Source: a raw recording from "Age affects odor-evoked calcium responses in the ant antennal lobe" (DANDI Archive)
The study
The authors image odour responses in the antennal lobe of living clonal raider ants (Ooceraea biroi) and ask whether odour coding differs between young, nurse-like ants (about two weeks old) and older, forager-like ants (about two months old). Ants received five general odorants, two alarm pheromones or paraffin oil solvent; odours were at 3% or 48%.

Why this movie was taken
It is one recording of that collection, not chosen for its content: a 61-day-old clonal line B worker given 48% 3-hexanone, a general odorant. The same ant has another 3-hexanone recording. GCaMP6s (brighter when calcium rises) is in Orco-positive olfactory sensory neurons, whose axons end in the glomeruli. Two-photon view of the right antennal lobe; up is lateral, right anterior, though the picture may be rotated or mirrored. Top row: mean of 4 planes 25-70 µm deep; bottom: 85-130 µm; other depths are missed. Left: fluorescence; right: dF/F against the first 3 volumes (dark grey none, brighter a rise, black a fall). 40 volumes, 1.21 s apart, 0-47.18 s; odour triggered 2.4-7.4 s. Pixels 0.385 µm. Aligned in x and y only; depth shifts can cause flicker or mottling, and bleaching slow dimming.

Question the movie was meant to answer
Does calcium in the imaged glomeruli change around the odour stimulus, and if so where, when and in which direction?

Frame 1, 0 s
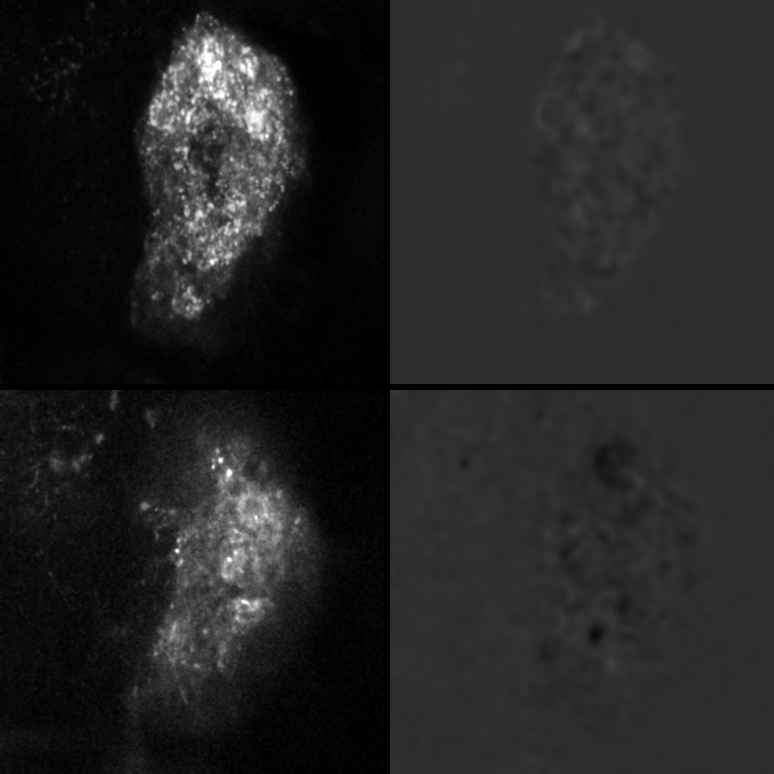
Orco-positive olfactory sensory neurons send their axons from the antenna into this antennal lobe, where they form the bright, granular neuropil in both depth ranges. In insects, an odorant receptor and Orco together form a cation channel, and neurons sharing a receptor generally converge on one glomerulus. Odour binding depolarises them, spikes reach the terminals, and calcium entry triggers transmitter release onto projection neurons and local interneurons, which are unlabelled here. GCaMP6s therefore reports the lobe's sensory input. The experiment asks which glomeruli 48% 3-hexanone recruits in this 61-day-old worker, starting at about 2.4 s.

The terminals are now at pre-odour baseline. Their uneven resting fluorescence probably reflects differences in axon density, sensor level and resting calcium, so a bright patch is not necessarily an active one. The dim centre of the shallow lobe is probably core neuropil with few sensory terminals. The shallow planes show almost no change, partly because this volume helps define the baseline. In the deeper planes, a rounded patch near the lateral end and a small spot nearer the medial end sit slightly below baseline, meaning they were brighter in the next two volumes. Spontaneous firing or a small depth shift could explain that; the odour has not yet been triggered.

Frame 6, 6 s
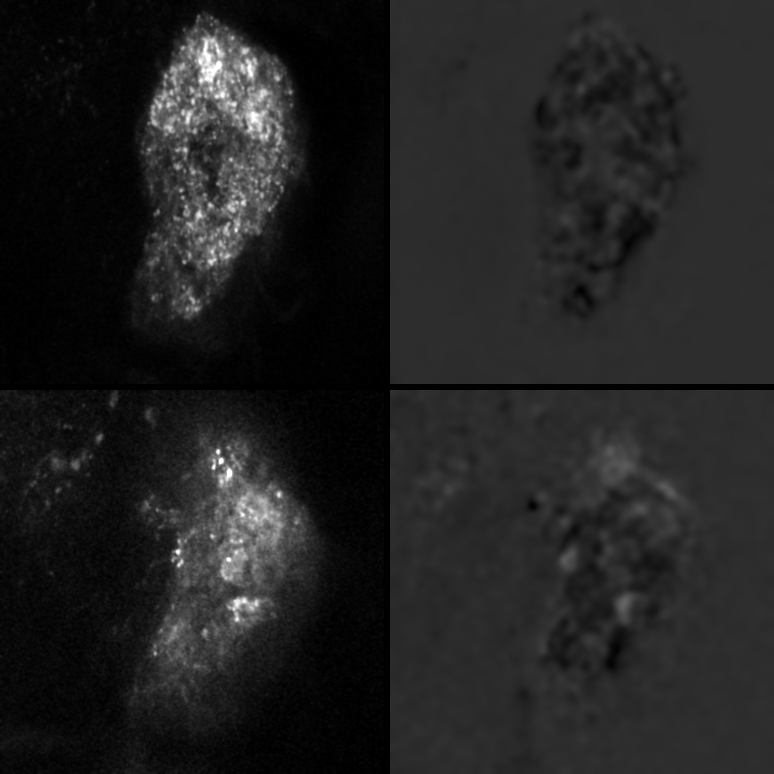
Well into the odour pulse, the sensory terminals show no clear, sustained calcium rise that can be assigned to 3-hexanone. Through 4-5 s the deeper neuropil stays close to baseline or slightly below it. At 6 s, within one volume, the rounded lateral patch, a thin strip along the neighbouring edge and two small spots in mid-lobe rise modestly, while the terminals around them fall.

Those spots could be single glomeruli whose receptor neurons have begun to fire. However, the resting texture of the deep lobe changes in the same volume, and rises sit beside falls, so a depth shift explains the pattern at least as well. The lateral patch also brightened at about 2.4 s, too close to the trigger to credit to odour, then faded, so it fluctuates without clear odour drive. The shallow terminals drift mostly downward, patchily, from before the pulse, which suggests movement and perhaps bleaching more than silenced input. A real response should persist in the same glomeruli over the next volumes.

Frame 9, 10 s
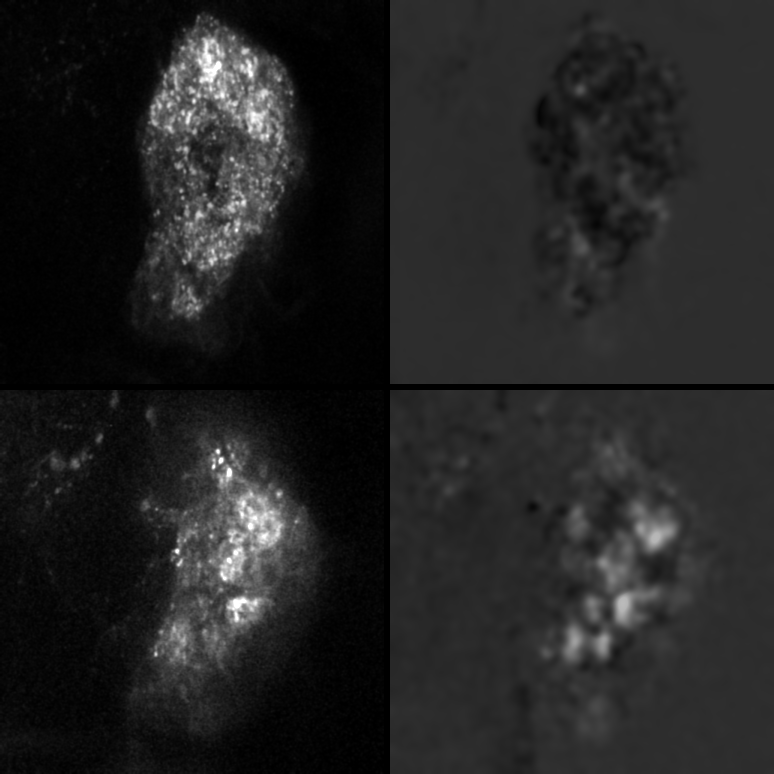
Several deep groups of sensory terminals now raise their calcium together, the first change here that looks like an odour response. By 7 s an anterior-lateral and a central patch join the mid-lobe spot. By 8 s a medial pair that had been below baseline has risen too, with fainter spots at the posterior side, and at 10 s most are brighter still. The mid-lobe spot keeps growing, and its glomerulus as a whole is about 25% brighter than at rest, so calcium has risen there. Its centre of brightness has also moved about 1 µm posteriorly, so displacement probably exaggerates the spot. The lateral-end patch only fluctuates.

Separate spots with quiet gaps suggest that 3-hexanone drives several receptor classes, each feeding its own glomerulus, rather than all Orco-positive neurons. The late rise, continuing past valve closure, probably combines delivery lag, odour lingering at the antenna and slow GCaMP6s kinetics.

Shallow terminals stay mostly below baseline, but at 10 s a compact patch directly above the deep medial pair rises by about 20%, perhaps the upper part of a responding glomerulus. Texture changes in both depth ranges suggest that movement contributes, so exact amplitudes and glomerular borders are uncertain.

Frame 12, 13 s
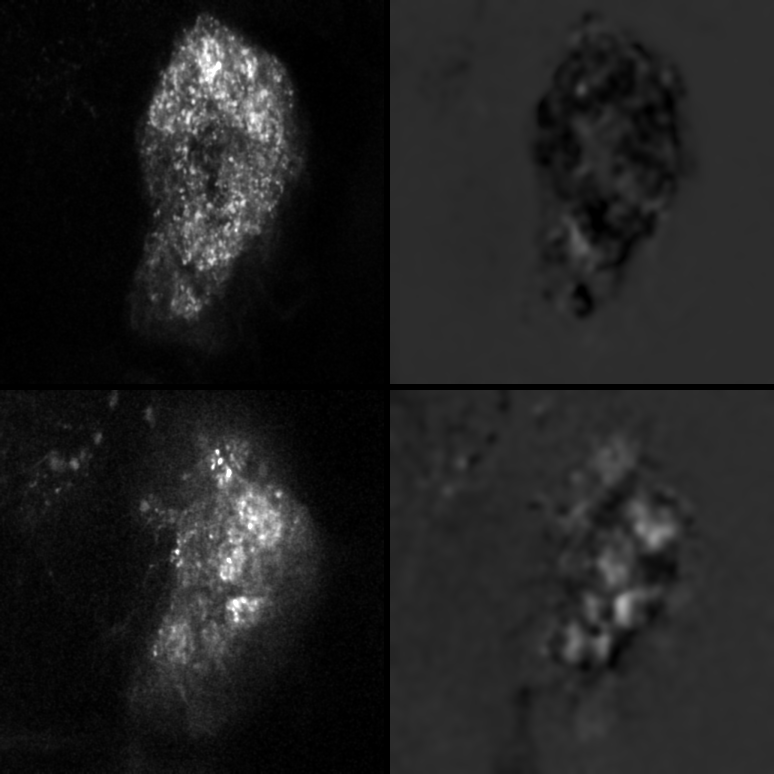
The recruited deep terminals are past their peak, and calcium is falling slowly and unevenly. The anterior-lateral group, the central patch and the medial pair dim from 10 to 13 s, and a small posterior spot falls to less than half its peak. The mid-lobe spot seems to hold best, but its glomerulus as a whole drops from about 26% to 11% above rest as its anterior half sinks below baseline. The spot's strength therefore owes something to displacement. Differences in receptor affinity and adaptation could add to the separate time courses.

The signal outlasts valve closure by more than 5 s, probably too long for GCaMP6s decay alone. Odour lingering at the antenna, or receptor neurons that keep firing, could sustain it.

The shallow medial patch above the deep pair keeps rising, to nearly 30% at about 12 s, and is starting to fall at 13 s. It is the clearest shallow candidate for an odour response, although it sits in tissue that is darkening around it. The other shallow terminals have fallen further, especially along the rim and nearer the medial end. Inhibition of terminals could lower calcium, but the thin dark borders that deepen at both depths favour movement. The diffuse lateral-end patch is modestly raised at 12-13 s, but given its earlier fluctuations I would not credit it to odour.

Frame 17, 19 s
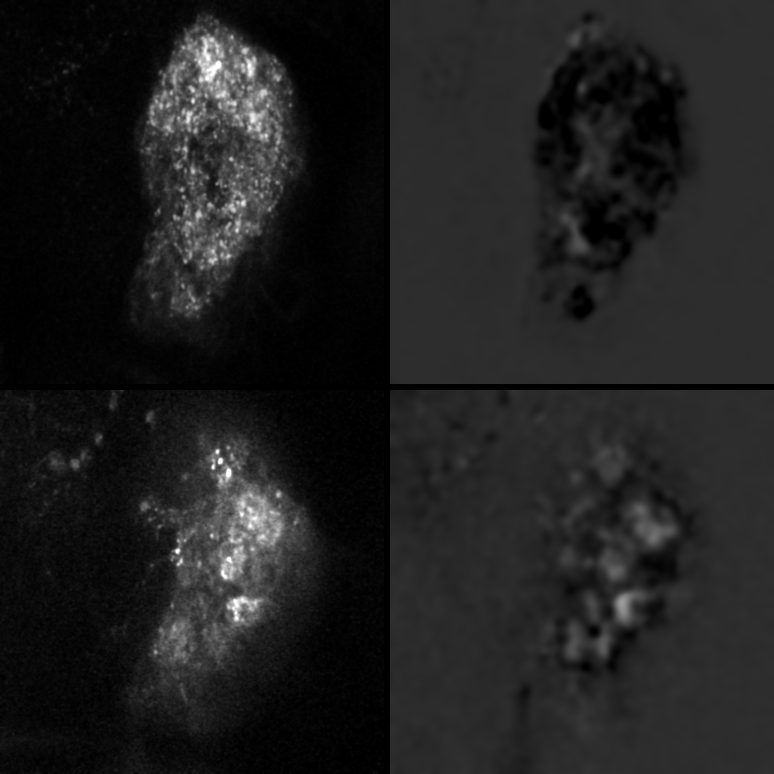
The recruited deep terminals are slowly losing calcium without adding any new glomeruli. From 13 to 19 s the anterior-lateral group, the central patch and the medial pair all fade gradually, yet remain above baseline almost 12 s after the valve closed. The shallow patch above the medial pair fades alongside them, from about 20% to 14%. Such a long tail probably reflects odour still leaving the antenna or receptor neurons that fire on after it. Bleaching may exaggerate the decline, and a lasting depth offset could hold part of the signal up. The mid-lobe spot is now the strongest, but only the posterior half of its glomerulus is raised while the anterior half lies below baseline. The glomerulus as a whole is only about 7% above rest at 19 s, so the spot does not show a more persistent receptor class.

At 16 s the mid-lobe spot and lateral-end patch dip while the shallow deficit eases slightly, all partly reversing by 19 s. A change shared across depths like this favours brief movement over calcium signalling. The other shallow terminals then darken further, especially in the lateral half, without a matching odour-timed onset, so I still would not call this inhibition.

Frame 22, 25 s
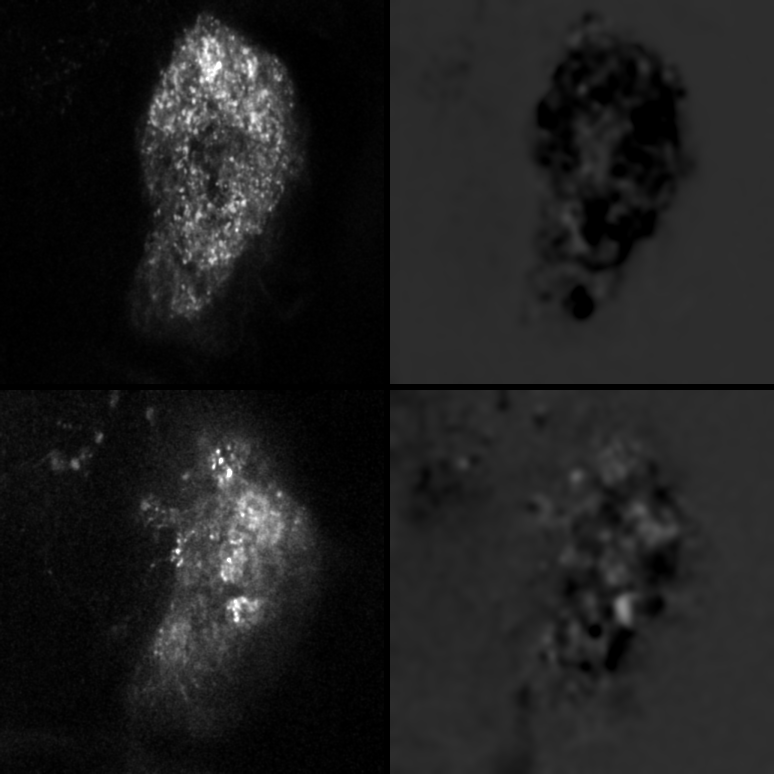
The recruited deep terminals are returning towards baseline, in keeping with 3-hexanone clearing and receptor neurons firing less. By 25 s the anterior-lateral group and central patch are down to a weak rise, the medial pair has almost disappeared, and the shallow patch above that pair is back near baseline. The decline is not all calcium: the anterior-lateral group loses about half its remaining signal in one volume at about 21 s, just as the mid-lobe spot and the lateral-end patch drop too, and then barely changes to 25 s. A small depth shift probably adds to a slower decay. No new glomerulus joins with a sustained rise; granules at the lateral end and posterior edge brighten only faintly at 25 s.

The mid-lobe spot still stands out, but it has narrowed to a strip beside a deepening dark patch, and a dark band now borders the medial pair on its anterior side. Paired rises and falls like these are more likely a lasting tissue shift than neighbouring glomeruli with opposite responses. The mid-lobe glomerulus as a whole is back at or just below its resting brightness, so its early rise remains the better odour evidence.

The other shallow terminals stay below baseline with little recovery, as slow drift and bleaching would predict.

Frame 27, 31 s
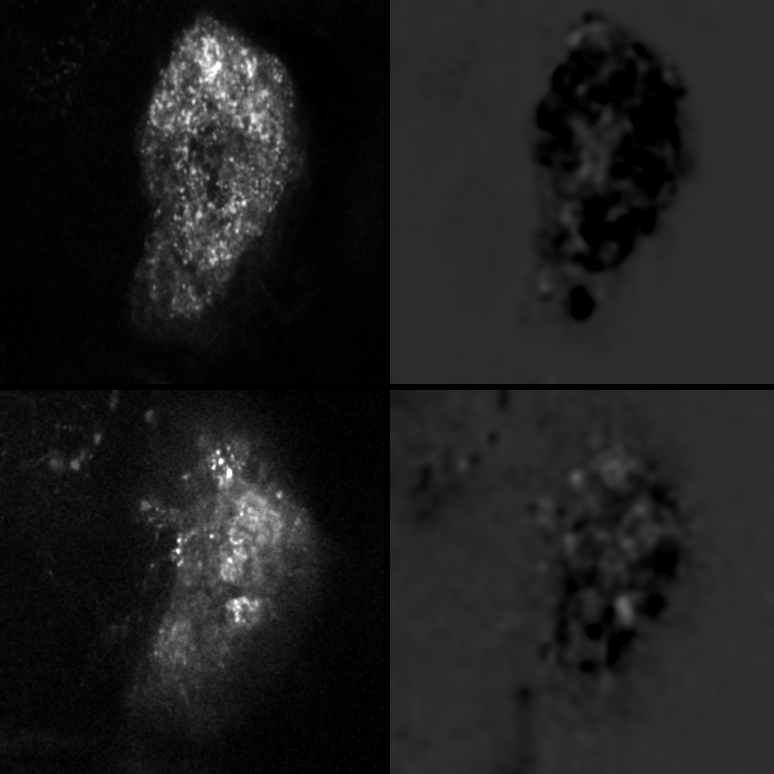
The sensory terminals recruited by 3-hexanone are now close to resting calcium, as expected once odour has left the antenna and receptor neurons have stopped firing strongly. From 25 to 31 s the anterior-lateral group fades to a faint rise and the central patch nearly merges with its surroundings, with no new glomerulus joining in. The core of the lateral-end patch and a small granule beside it brighten at about 27 s and then stay weakly raised. Fine fibres at the posterior edge also rise faintly at 27-29 s and sink back by 30 s. These changes begin about 20 s after valve closure and lie over structures already bright at rest, so a small depth shift or spontaneous activity is likelier than odour drive.

The mid-lobe spot keeps its strength until about 29 s, then dims by 31 s. Its rise follows the posterior edge of a brightly resting glomerulus while the tissue just anterior to it darkens, the pairing expected if that glomerulus has shifted slightly. Summed over the whole glomerulus, the signal is at or below rest, so the late spot is probably mostly displacement.

Deep falls spread along the anterior rim and medial half, and the shallow terminals also darken a little further. So gradual a decline, long after the odour and at both depths, fits bleaching plus drift better than inhibition, though dF/F alone cannot exclude falling resting calcium.

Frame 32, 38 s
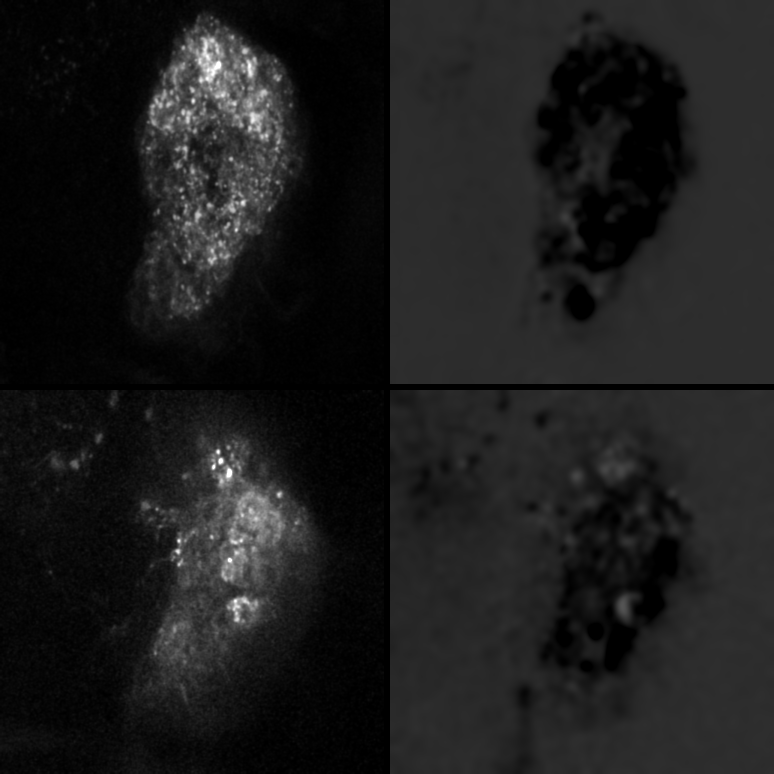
The recruited sensory terminals have lost their 3-hexanone signal: by 38 s the anterior-lateral group is down to faint traces among falling tissue, and the central patch is no longer distinct. No new glomerulus joins in. The falls in the deep planes merge along the anterior rim and through the middle and medial lobe, while shallow terminals dim slightly further, as continuing bleaching and drift would predict.

The mid-lobe rise alternates between a short strip and a crescent from one volume to the next, always along the posterior edge of its brightly resting glomerulus, with the dark area staying on the anterior side. Calcium throughout one glomerulus would not normally make such a one-sided edge, so displacement now probably accounts for most of it.

The core of the lateral-end patch stays modestly raised. It overlies brightly resting granules and outlasts the clear responses, so a depth offset or slow spontaneous activity is likelier than odour drive. The posterior-edge fibres brighten faintly again at 33 s and then fade.

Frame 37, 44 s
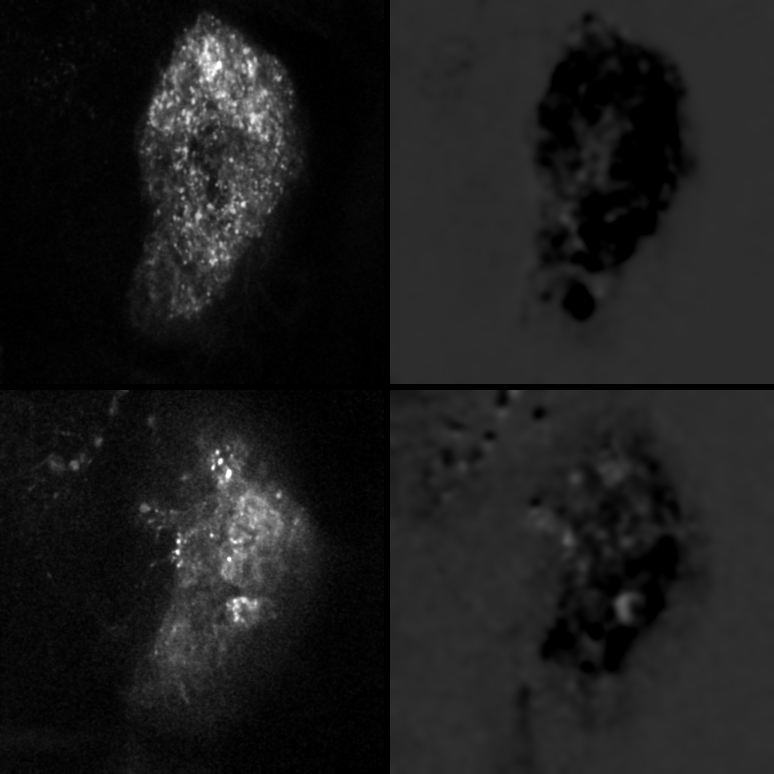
The sensory terminals show no renewed odour response: the anterior-lateral group and central patch stay indistinct, so the receptor neurons recruited by 3-hexanone have probably stopped firing above their resting rate.

Fine fibres along the posterior edge of the deep lobe brighten faintly again at 40 s and partly remain so at 44 s. The same edge rose at 27-29 s and at 33 s, so this is a recurrence, and it overlies granules that are already bright at rest. Around the same time, the lateral-end patch weakens after 40 s, and separate labelled structures outside the lobe develop neighbouring rises and falls. Changes of this kind inside and outside the glomeruli point to a small tissue or depth shift, though spontaneous activity in the posterior-edge fibres cannot be excluded. The lateral-end patch's weakening also argues against lingering odour drive there.

The mid-lobe crescent persists beside its dark anterior side, still best explained mainly by displacement. From about 41 s its glomerulus looks hollow, with bright granules around a dimmer centre, as a slightly different optical section through it could produce. The shallow terminals remain well below baseline with little change, giving no new evidence for inhibition.

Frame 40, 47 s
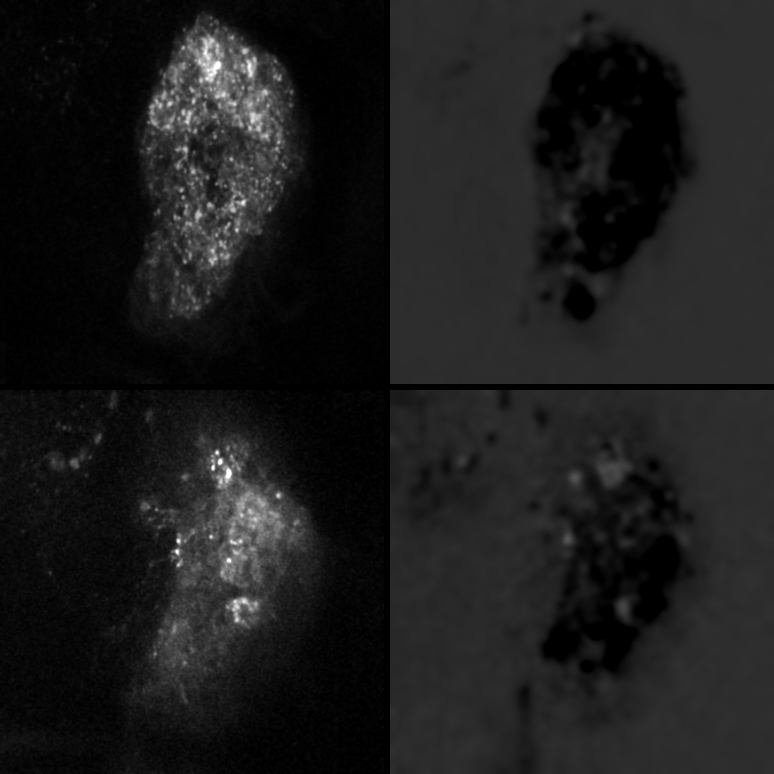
By the end of the recording, the sensory terminals have no clear residual 3-hexanone response, and the anterior-lateral group and central patch remain indistinct. The mid-lobe crescent persists to 46 s and then shrinks and dims at 47 s. Its glomerulus was already hollow-looking several volumes earlier, and its summed light falls only a few percent as the crescent shrinks. That fits a small shift better than a sudden calcium fall.

The lateral-end patch rises again from 45 s, so its weakening at 44 s was only a fluctuation; depth changes or spontaneous firing remain likelier than odour drive. The posterior-edge rise shrinks to a small spot, and the shallow terminals stay low.

Overall, the best evidence for an odour response is the group of deep glomeruli whose calcium rose together from about 6-10 s and mostly faded by the mid-30s. In the shallow planes one medial patch rose and fell at roughly the same time, peaking near 12 s, while the steady decline elsewhere does not establish inhibition. The same ant's repeat 3-hexanone recording shows anterior-lateral, mid-lobe and medial spots rising again from 6-8 s, so the deep response is reproducible; movement still leaves the exact set of responding glomeruli uncertain.

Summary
Orco-positive olfactory sensory neurons carry odour information from the antenna to glomeruli, where spikes let calcium into their terminals and trigger transmitter release. GCaMP6s reports this sensory input. At 0 s the terminals are near resting calcium, apart from small fluctuations in the deeper planes. During the pulse, a mid-lobe spot rises at about 6 s. An anterior-lateral group, a central patch and a medial pair join by 7-8 s, and the group is strongest at about 10 s, after valve closure. Separate active spots with quiet gaps suggest that 3-hexanone recruits several receptor classes. A shallow patch above the medial pair also rises, by nearly 30% at 12 s. Calcium is falling by 13 s. The medial pair and the shallow patch have almost gone by 25 s, and the anterior-lateral and central signals are indistinct by 38 s, probably because odour clears and firing subsides, with bleaching and small shifts adding to the decline. A mid-lobe crescent and a lateral-end patch last longer, but displacement or spontaneous activity could explain them. Most shallow terminals dim progressively, as bleaching and drift would predict.

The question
The movie answers it largely. Calcium rises in several deep groups of terminals: anterior-lateral, central, mid-lobe and a medial pair. The rise begins at about 6-8 s, is clearest at 10 s and has weakened by 25 s; comparing 0, 10 and 25 s shows this best. The same ant's repeat 3-hexanone recording shows anterior-lateral, mid-lobe and medial rises with the same onset. Its recording with the alarm pheromone 4-methyl-3-heptanol lacks the anterior-lateral, central and medial rises, which supports an odour-specific response. A solvent recording was not compared. The mid-lobe spot is less secure: a similar lopsided spot appears with the alarm pheromone, and the glomerulus shifts by about 1 µm here. The shallow planes show one candidate response, the medial patch, which has only a weak counterpart in the repeat. Falls at both depths persist or deepen through 38 and 47 s, and similar falls occur in the repeat, so they do not establish inhibition. Movement leaves the number of responding glomeruli and their amplitudes uncertain.

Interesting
1. Calcium outlasts the pulse. The anterior-lateral and central signals remain weakly raised at 25 s, and in the repeat the anterior-lateral signal is still clearly raised then. Receptor neurons may keep firing, or odour may linger. I am fairly sure of the tail, unsure of its cause. Measuring odour at the antenna with a photoionisation detector while recording sensilla would separate these.

2. A compact medial cluster loses signal. In the shallow planes, a resting-bright, glomerulus-sized cluster at the medial end is only patchily changed at 10 s but strongly reduced by 25 s, without recovery. It ends near 55% of its starting brightness while the shallow lobe as a whole keeps about 72%. The same cluster also dims with the alarm pheromone and in the repeat, so the loss is not specific to this odour or trial. Displacement or bleaching is likelier than reduced resting calcium; confidence in inhibition is low. Solvent trials with a calcium-insensitive reference and finer depth sampling could test this.

3. A mid-lobe glomerulus looks hollow. Its bright granules surround a dimmer centre most clearly at 41-46 s. Receptor terminals may concentrate in its outer layer, as stained receptor axons do in honeybee glomeruli [PMC4148592], but a changed depth could produce the same look. The glomerulus also turns ring-like in the alarm pheromone recording as it shifts, so the look does not depend on 3-hexanone. Confidence is low. Fixed, high-resolution stacks with synaptic and projection-neuron labels would show the layering.

